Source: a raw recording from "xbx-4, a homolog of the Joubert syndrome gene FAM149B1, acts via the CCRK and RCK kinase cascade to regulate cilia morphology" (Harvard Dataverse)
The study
The authors examine XBX-4, the C. elegans homolog of the Joubert syndrome protein FAM149B1, in sensory cilia of live wild-type worms and dyf-18 mutants (DYF-18 is the worm CCRK kinase). The collection covers amphid, phasmid and AWA cilia and was made for kymographs and particle-velocity measurements. All deposited recordings are included, whether or not the authors used them, so this one may be uneventful.

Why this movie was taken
It is one of the wild-type AWA recordings. It shows a live worm's head, imaged at the cilia of the AWA olfactory neuron. Grey is XBX-4::GFP, expressed from a gpa-4-derived AWA promoter (promoter and tag order inferred from the file name). Dendrites and tissue autofluorescence may also appear. Single plane, one channel (488 nm), full field 512 x 512 px, 0.133 µm per pixel; 239 frames, 0.301 s apart, 0 to 71.6 s. No stimulus is recorded; age, immobilisation and body orientation are unknown. Lightly smoothed, fixed contrast with gamma 0.5 (brightest spots may clip), no bleach correction. Apparently motion-aligned before deposit, so shifting black edges and whole-image jumps or rotations can be artefacts. Out-of-plane structures may be missed.

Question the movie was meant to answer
Where is XBX-4::GFP in wild-type AWA cilia, and does its distribution change over time, including any particle movement?

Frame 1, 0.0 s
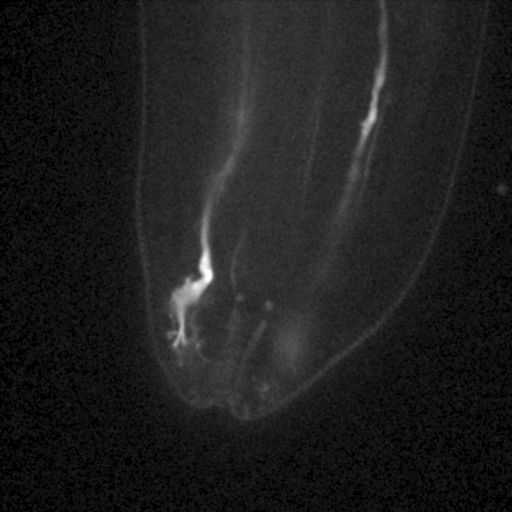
AWA is a paired olfactory neuron that sends a dendrite to the worm's nose, where it ends in a highly branched cilium wrapped by the amphid sheath glial cell. The cilium carries odorant receptors such as ODR-10, the diacetyl receptor, and its fine branches add receptive membrane. From other work, kinesin-2 motors carry intraflagellar transport (IFT) trains outward and dynein brings them back; kinases of the CCRK and MAK/ICK families tune this traffic and cilium length. XBX-4 is the worm homolog of a Joubert syndrome protein, so the recording asks whether it enters the cilium and whether it moves there, as IFT cargo would.

At the start, XBX-4::GFP fills one distal dendrite and is strongest at its swollen, bent ending and the fan-like expansion beyond, probably the periciliary region and proximal cilium, although no marker fixes that boundary. Thin, dimmer branches reach toward the nose tip, so some protein extends into the arbor. The other bright process, probably the opposite AWA dendrite, fades before its ending, most likely because it leaves the focal plane. Fainter lines along the midline may be buccal or pharyngeal cuticle. Varying brightness along the dendrites partly reflects focus, and one frame cannot show whether any XBX-4 is moving.

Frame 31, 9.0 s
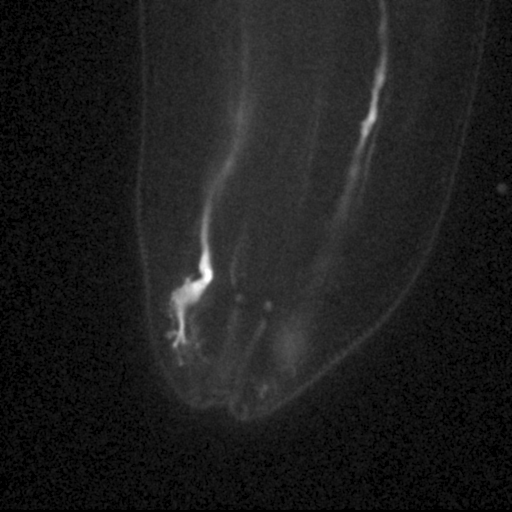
AWA holds XBX-4::GFP in a steady distribution over these nine seconds: the swollen dendritic ending and fan-like expansion stay brightest, and the forked branches keep both their shape and their dimmer signal. The arbor neither grows nor retracts, and no net redistribution of XBX-4 between dendrite and cilium is evident.

A stable pattern does not mean the molecules are still. Diffusion, or balanced entry and return by IFT, could renew the protein without changing its outline. In other worm cilia, IFT trains move at roughly 0.5-1.3 µm/s, so one could cross the main branch, about 5 µm long, within this interval, shifting only 0.2-0.4 µm from one frame to the next. No discrete spot can be followed along it in either direction, although the bright proximal pool could hide trains carrying only a few per cent of its signal. The fainter distal branch and midline lines vary slightly in clarity, probably through small focus shifts rather than protein movement.

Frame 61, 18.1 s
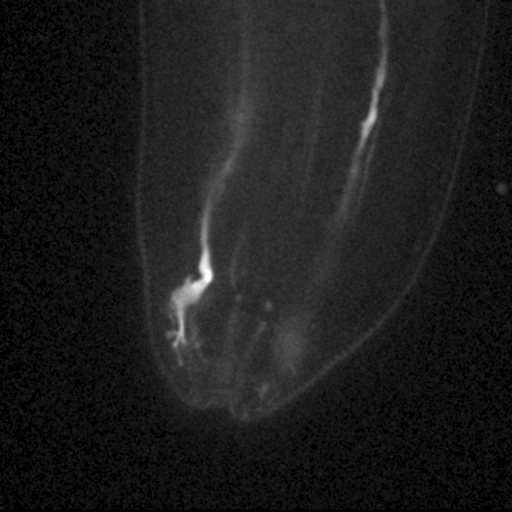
AWA keeps its XBX-4 distribution and its cilium architecture unchanged through 18 s: the dendritic ending and proximal fan remain brightest, and the forked tips stay in place without extending, retracting or gaining signal. That fits a mature arbor held by its glial sheath; in other work, AWA branches elaborate over development, far more slowly than this interval.

The fainter secondary branch beside the main one, its twig and the fine strand beside the opposite dendrite also hold their signal over these nine seconds, so XBX-4 is not entering new branches. Electron microscopy shows AWA branches spreading dorsally and ventrally into neighbouring lips within the sheath cell [PMC3965213], so this branch may look faint partly because it lies off the plane that holds the main one. The thin strand running alongside the opposite dendrite could be a second labelled process, possibly ASI, since full-length gpa-4 is also active there [PMC8377519], but this is a guess.

No XBX-4 spot can be traced outward or back. This leaves a largely diffuse or slowly exchanging pool plausible, without excluding weak IFT-associated movement beneath it.

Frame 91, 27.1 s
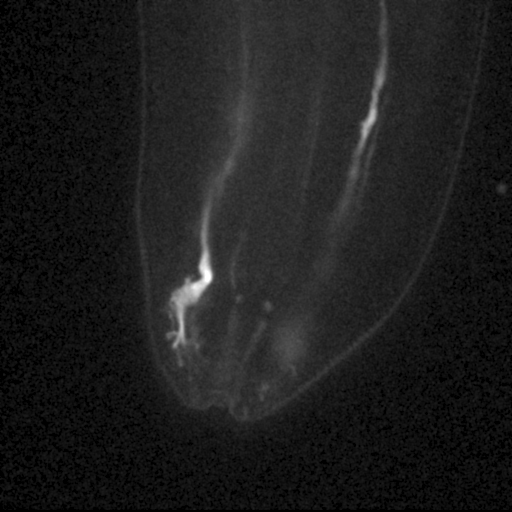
AWA still shows no net movement of XBX-4 between dendrite and cilium: the pool at the dendritic ending and proximal fan persists, and the forked branches neither lengthen nor shorten. The twig of the secondary branch dims by about a fifth, more than the 3-5% fading of the surrounding tissue, while the main branch brightens by nearly a tenth. Opposite changes in neighbouring branches suggest a slight focus shift rather than XBX-4 leaving one of them. The strand beside the opposite dendrite weakens near 24 s but has recovered by now, so it is not losing protein either.

The opposite dendrite adds a clue. Its small bright swelling stays in the same place throughout, whereas a vesicle or cargo cluster carried by dendritic motors at around 1 µm/s would have moved several micrometres. The swelling is therefore more likely a fixed widening of the dendrite filled with XBX-4, or a stationary deposit, than cargo in transit. No travelling spot is resolved in the cilium either, so any IFT-linked fraction remains hidden beneath the steady pool, if it exists.

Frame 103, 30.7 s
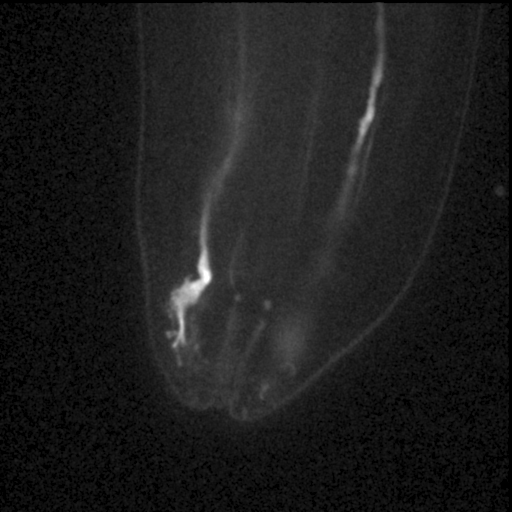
AWA keeps its XBX-4 pool at the dendritic ending and proximal fan, and the forked branches persist without extending or retracting. No spot can be followed along dendrite or cilium.

The change here is mechanical: the opposite dendrite, its swelling and the nearby body wall shift by about 0.3-0.6 µm toward the midline, while the aligned AWA ending stays nearly put. Structures moving together suggest a slight head movement or tilt, with some contribution from image alignment, rather than transport. The swelling keeps its place along the dendrite, which strengthens the view that it is fixed.

As the head moves, the main branch brightens by about a fifth and the secondary branch beside it dims by more than a quarter. XBX-4 passing from one branch to the other would have to travel back through the fan, and no such traffic is seen; a tilt that brings one branch into the focal plane and takes the other out explains both. Near the nose on the opposite side, a short curved strand and a small branched shape, present since the start, persist. They are possibly distal twigs of the opposite AWA cilium, with the broad blur behind them its out-of-focus ending, which hints that XBX-4 reaches fine distal branches on both sides.

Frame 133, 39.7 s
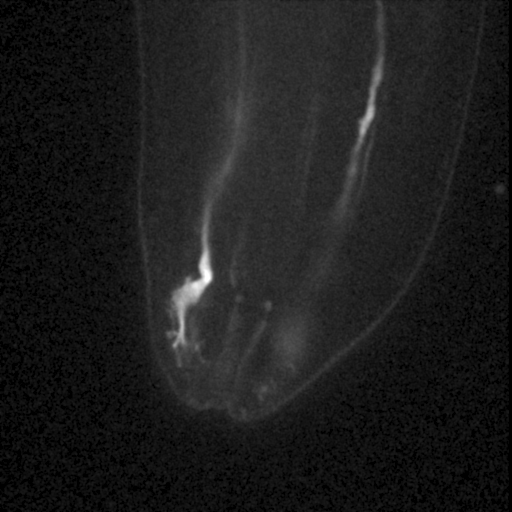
AWA goes through a brief focus excursion in this interval without redistributing its XBX-4. As the head swings farther, the opposite dendrite lies about 0.5 µm from its starting place between roughly 32 and 37 s, then returns about halfway. Over the same seconds, the proximal 3-4 µm of the main branch brighten to nearly one and a half times their level at 27.1 s, the fan brightens a little, and the secondary branch falls to little over half; by 39.7 s all three are close to their earlier levels.

A pulse of XBX-4 delivery would be expected to enter at the base and travel outward. Here the brightening appears along the whole stretch within about half a second, no later at its distal end than at its base, too fast for IFT at about 1 µm/s, and it ends when the head swings back. Tilt through the focal plane is therefore the likelier cause, and the returning secondary branch and its twig are pre-existing branches.

The swelling in the opposite dendrite holds its position along the process, now for about 40 s, too long for actively transported cargo unless it were paused. The curved strand and small branched shape near the nose also persist. No spot can be followed, so IFT-linked movement remains unresolved.

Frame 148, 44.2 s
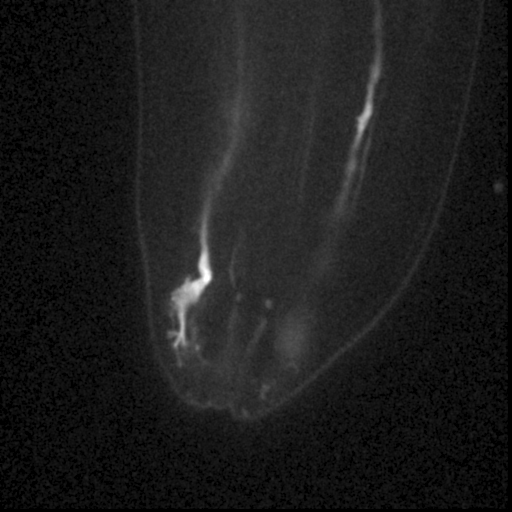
AWA shows no net change in XBX-4 over these 4.5 s. The pool at the dendritic ending and proximal fan persists, the main forked branch keeps its tips, and no spot can be followed between dendrite and cilium.

The head begins a second swing: the opposite dendrite and both body walls move about 0.2-0.4 µm the same way, and the swelling moves with its dendrite while keeping its place along it. The stretch of that dendrite farther back dims by about a sixth, while the twig of the secondary branch and the curved strand on the opposite side of the nose become slightly clearer. Some structures sharpening while another fades fits a small tilt or focus change better than bleaching or XBX-4 delivery.

A small bright knob at the root of the twig brightens until about 43 s and then dims, but it does not travel along the branch. It is therefore more likely a branch point or a process seen end-on than a moving particle. XBX-4 appears stably distributed at this resolution, although exchange within the bright pool cannot be excluded.

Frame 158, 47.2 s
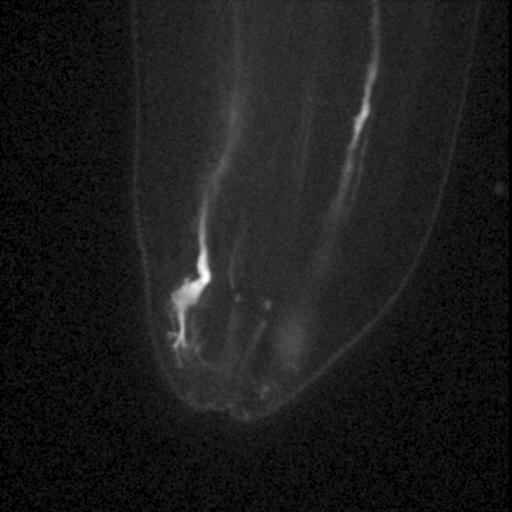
AWA keeps XBX-4 concentrated at the dendritic ending and proximal fan, and the main forked branch neither extends nor retracts over these 3 s. No spot can be followed along the dendrite or cilium, so any exchange or IFT-linked movement remains hidden within a steady pool.

The head itself moves slightly. Both dendrites, the opposite swelling and both body walls shift the same way behind the nose by about 0.3-0.5 µm, while the aligned AWA ending stays almost fixed. That pattern fits a bend or rotation of the head, or residual alignment error, rather than transport; the swelling again keeps its place along its dendrite.

With this movement, the last few micrometres of dendrite behind the ending brighten by about a fifth and the main branch dims by about a tenth. The brightening comes along the whole stretch together rather than as a front moving from the cell body, so a tilt bringing that stretch into focus is likelier than new XBX-4 arriving. The faint line behind the nose on the midline is a stable pair of parallel lines about 0.9 µm apart, which favours the cuticle-lined pharyngeal lumen over a labelled neurite, though no marker confirms it.

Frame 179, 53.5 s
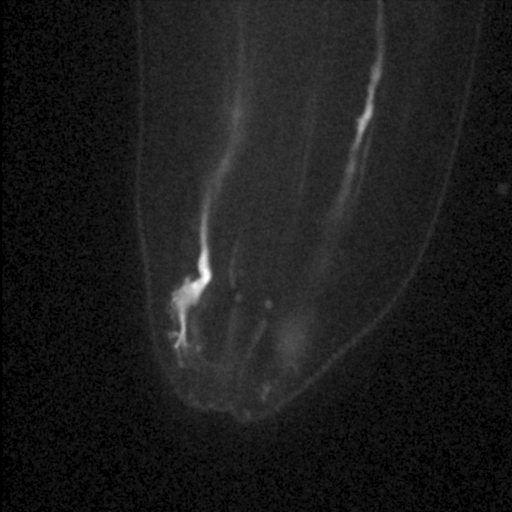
AWA keeps its XBX-4 distribution over these 6 s: the pool stays at the dendritic ending and proximal fan, and the main forked branch neither extends nor retracts. A faint bright patch farther back along this dendrite holds its place. The dendrite there is blurred to about 2.5 µm wide, against 0.9 µm near its ending, so the patch is probably a stretch lying out of the focal plane rather than travelling cargo. No spot can be followed toward or away from the cilium.

Both dendrites and both sides of the body wall swing part of the way back together behind the nose, by more with distance from the aligned ending. This looks like a slight rotation of the whole head, or of the aligned image, rather than transport. The twig from the secondary branch fades again, most simply through focus, as before.

The midline line keeps its double profile and spacing, as expected of two walls of a lumen and not of a single labelled neurite passing through focus.

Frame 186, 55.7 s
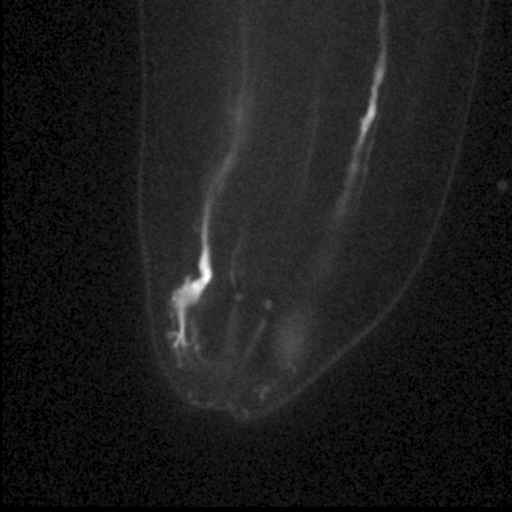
AWA keeps XBX-4 concentrated at the dendritic ending and proximal fan, and its main forked branch neither grows nor shrinks. The secondary branch beside it becomes clearer again, and its fine twig, curving toward the nose, gains about a third in contrast. The whole process is more than 7 µm long, and its outer half sharpens within about 2 s, faster than filling from the base at typical IFT speeds would allow. That favours a pre-existing, XBX-4-containing branch re-entering the focal plane.

At the same time both dendrites and both body walls swing the same way by about 0.4 µm. The distal dendrite behind the ending dims by about a tenth, as does the main branch, while the stretch of the opposite dendrite farther back brightens by about a sixth. These opposite changes, undoing those of the earlier swing, fit the head tilting back through the focal plane, with some alignment error.

On the opposite side of the nose, the small branched shape and curved strand persist, consistent with distal twigs of the other AWA cilium. No travelling spot can be followed, so any IFT-linked XBX-4 remains unresolved.

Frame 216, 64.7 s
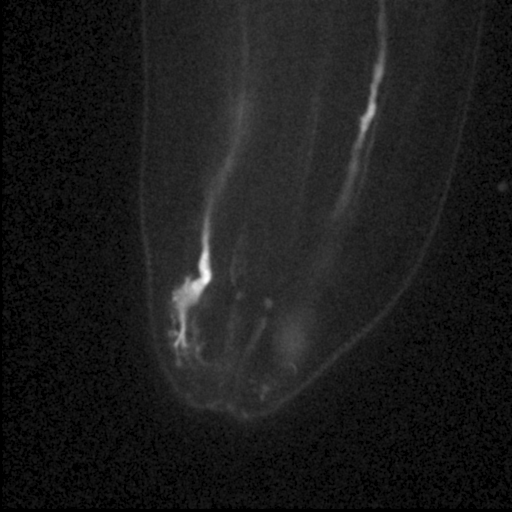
AWA ends this 9 s interval with XBX-4 where it began: concentrated at the dendritic ending and proximal fan, dimmer in the forked branches, with no growth, retraction or net redistribution. The main branch dims by about a sixth and looks slightly broader, while the twig of the secondary branch gains about a third. General fading accounts for only a few per cent of this, and the opposite changes in neighbouring branches again fit focus better than loss of protein. The side twig at the near fork keeps its signal.

Both body walls behind the nose lie about 0.25 µm closer to the midline, whereas a simple head tilt would move them the same way. The focal plane has therefore probably shifted to a slightly narrower level of the head, although a small muscle contraction is possible. A depth change would also explain the exchange of clarity between the two branches.

No spot can be followed toward or away from the cilium, so IFT-linked XBX-4 remains unresolved.

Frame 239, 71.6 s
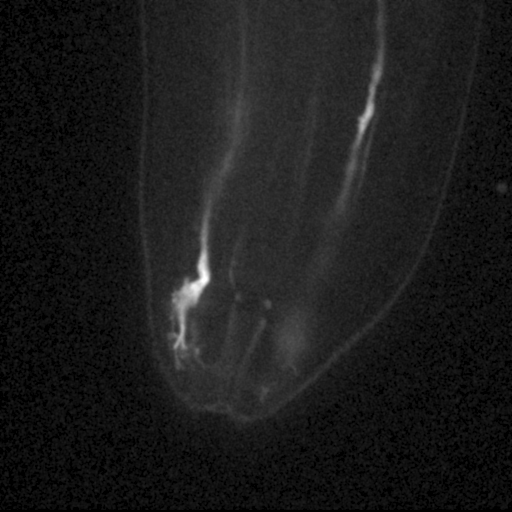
AWA finishes the recording with its XBX-4 distribution and arbor essentially unchanged: the pool still fills the dendritic ending and proximal fan, and the forked branches keep their positions without extending or retracting. The main branch regains about a fifth of its brightness while the secondary branch and its twig fade slightly, the same exchange seen in earlier focus shifts. Both dendrites and body walls also move very slightly the same way, consistent with a small head movement or residual misalignment.

Over nearly 72 s, XBX-4 therefore appears stably concentrated near the ciliary base, with less signal in the branches, although their thinness also lowers their brightness. Other work has detected IFT in the proximal AWA stalk and found that it is not needed to maintain the adult arbor [PMC11593760], so a stable outline says little about transport. IFT at typical worm speeds would have had time for several passes, yet no spot can be followed in either direction. Diffusing or balanced, weakly IFT-associated XBX-4 could both look like this; photobleaching recovery or a co-imaged IFT marker would help separate them.

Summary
AWA detects odours through a branched cilium at its dendrite tip. In other cilia, IFT motors carry cargo outward and back, and CCRK/MAK-family kinases tune this traffic; XBX-4 is reported to act on the CCRK kinase DYF-18 [PMC9391949]. In this wild-type worm, XBX-4::GFP filled the dendrite and was brightest at its bent ending and the fan-like expansion beyond, probably the periciliary region and proximal cilium. The forked branches held dimmer signal.

This pattern persisted from 0 to 71.6 s, without net growth, retraction or redistribution. The largest change was brief: from about 31 to 38 s the proximal main branch brightened to nearly one and a half times its earlier level while the secondary branch fell to little over half, and both then recovered. The brightening appeared along 3-4 µm within about half a second and coincided with a 0.5 µm head swing, so tilt through the focal plane explains it better than XBX-4 delivery. A second swing, largest at 47-49 s (about 0.9 µm), brought smaller exchanges that had mostly reversed by 55.7 s. The opposite dendrite's swelling kept its place along the process, so it was not cargo in steady transit. A steady outline could hide diffusion or balanced IFT exchange.

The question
The movie answers this partly. XBX-4::GFP lies in the AWA dendrite, concentrates at its ending and proximal expansion, and extends into distal branches; 0.0, 44.2 and 71.6 s show this best. Without a transition-zone marker, the ciliary boundary is inferred, and thickness, focus and slight clipping at the bent ending prevent brightness from giving concentration. The overall distribution is stable. Dendrite and background tissue both fade by about a fifth, as expected of bleaching; the fan ends near its starting brightness, but its focus varies too much to read this as accumulation.

Particle movement was not seen. Kymographs of all 239 frames show no track in either direction along the distal dendrite, fan, main branch, secondary branch or opposite dendrite. A steadily moving spot a tenth as bright as the local signal, at 0.5-1.2 µm/s, would usually have stood out in the dendrites, fan and main branch; at the faster speed, the fine secondary branch would need about a fifth. Weaker or densely overlapping trains remain possible, so this limits IFT-linked XBX-4 without excluding it.

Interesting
1. A thin strand runs about 1.4 µm beside the opposite dendrite throughout, most distinct in the first 20 s. It could be a second labelled neuron, possibly ASI, or an AWA side process. Its presence is fairly certain, its identity is not. An AWA-specific membrane marker with an ASI marker, imaged as a z-stack, would decide.

2. Fine projections edge the proximal expansion in all parts of the recording. They may be short cilium branches arising near the base, giving XBX-4 access to much of the arbor. Alternatively, they could be periciliary processes, which multiply in AWA when IFT is lost for long periods [PMC11593760]. Confidence is moderate because focus changes their visibility. A membrane marker with a transition-zone marker in z-stacks could map them, and ratio imaging could test whether XBX-4 is enriched or simply fills the volume.

3. Two small spots flank the midline, about 4 µm apart, each behind a line running toward the mouth, and farther back a stable double line about 0.9 µm wide follows the midline. Another wild-type recording (AWA-wt_063) shows a similar pair of spots and lines, so they are probably regular anatomy, such as buccal cuticle or its supporting tissue, with the double line marking the pharyngeal lumen. Labelled sensory endings remain possible for the spots. Confidence is low to moderate. Non-transgenic siblings would reveal autofluorescence.

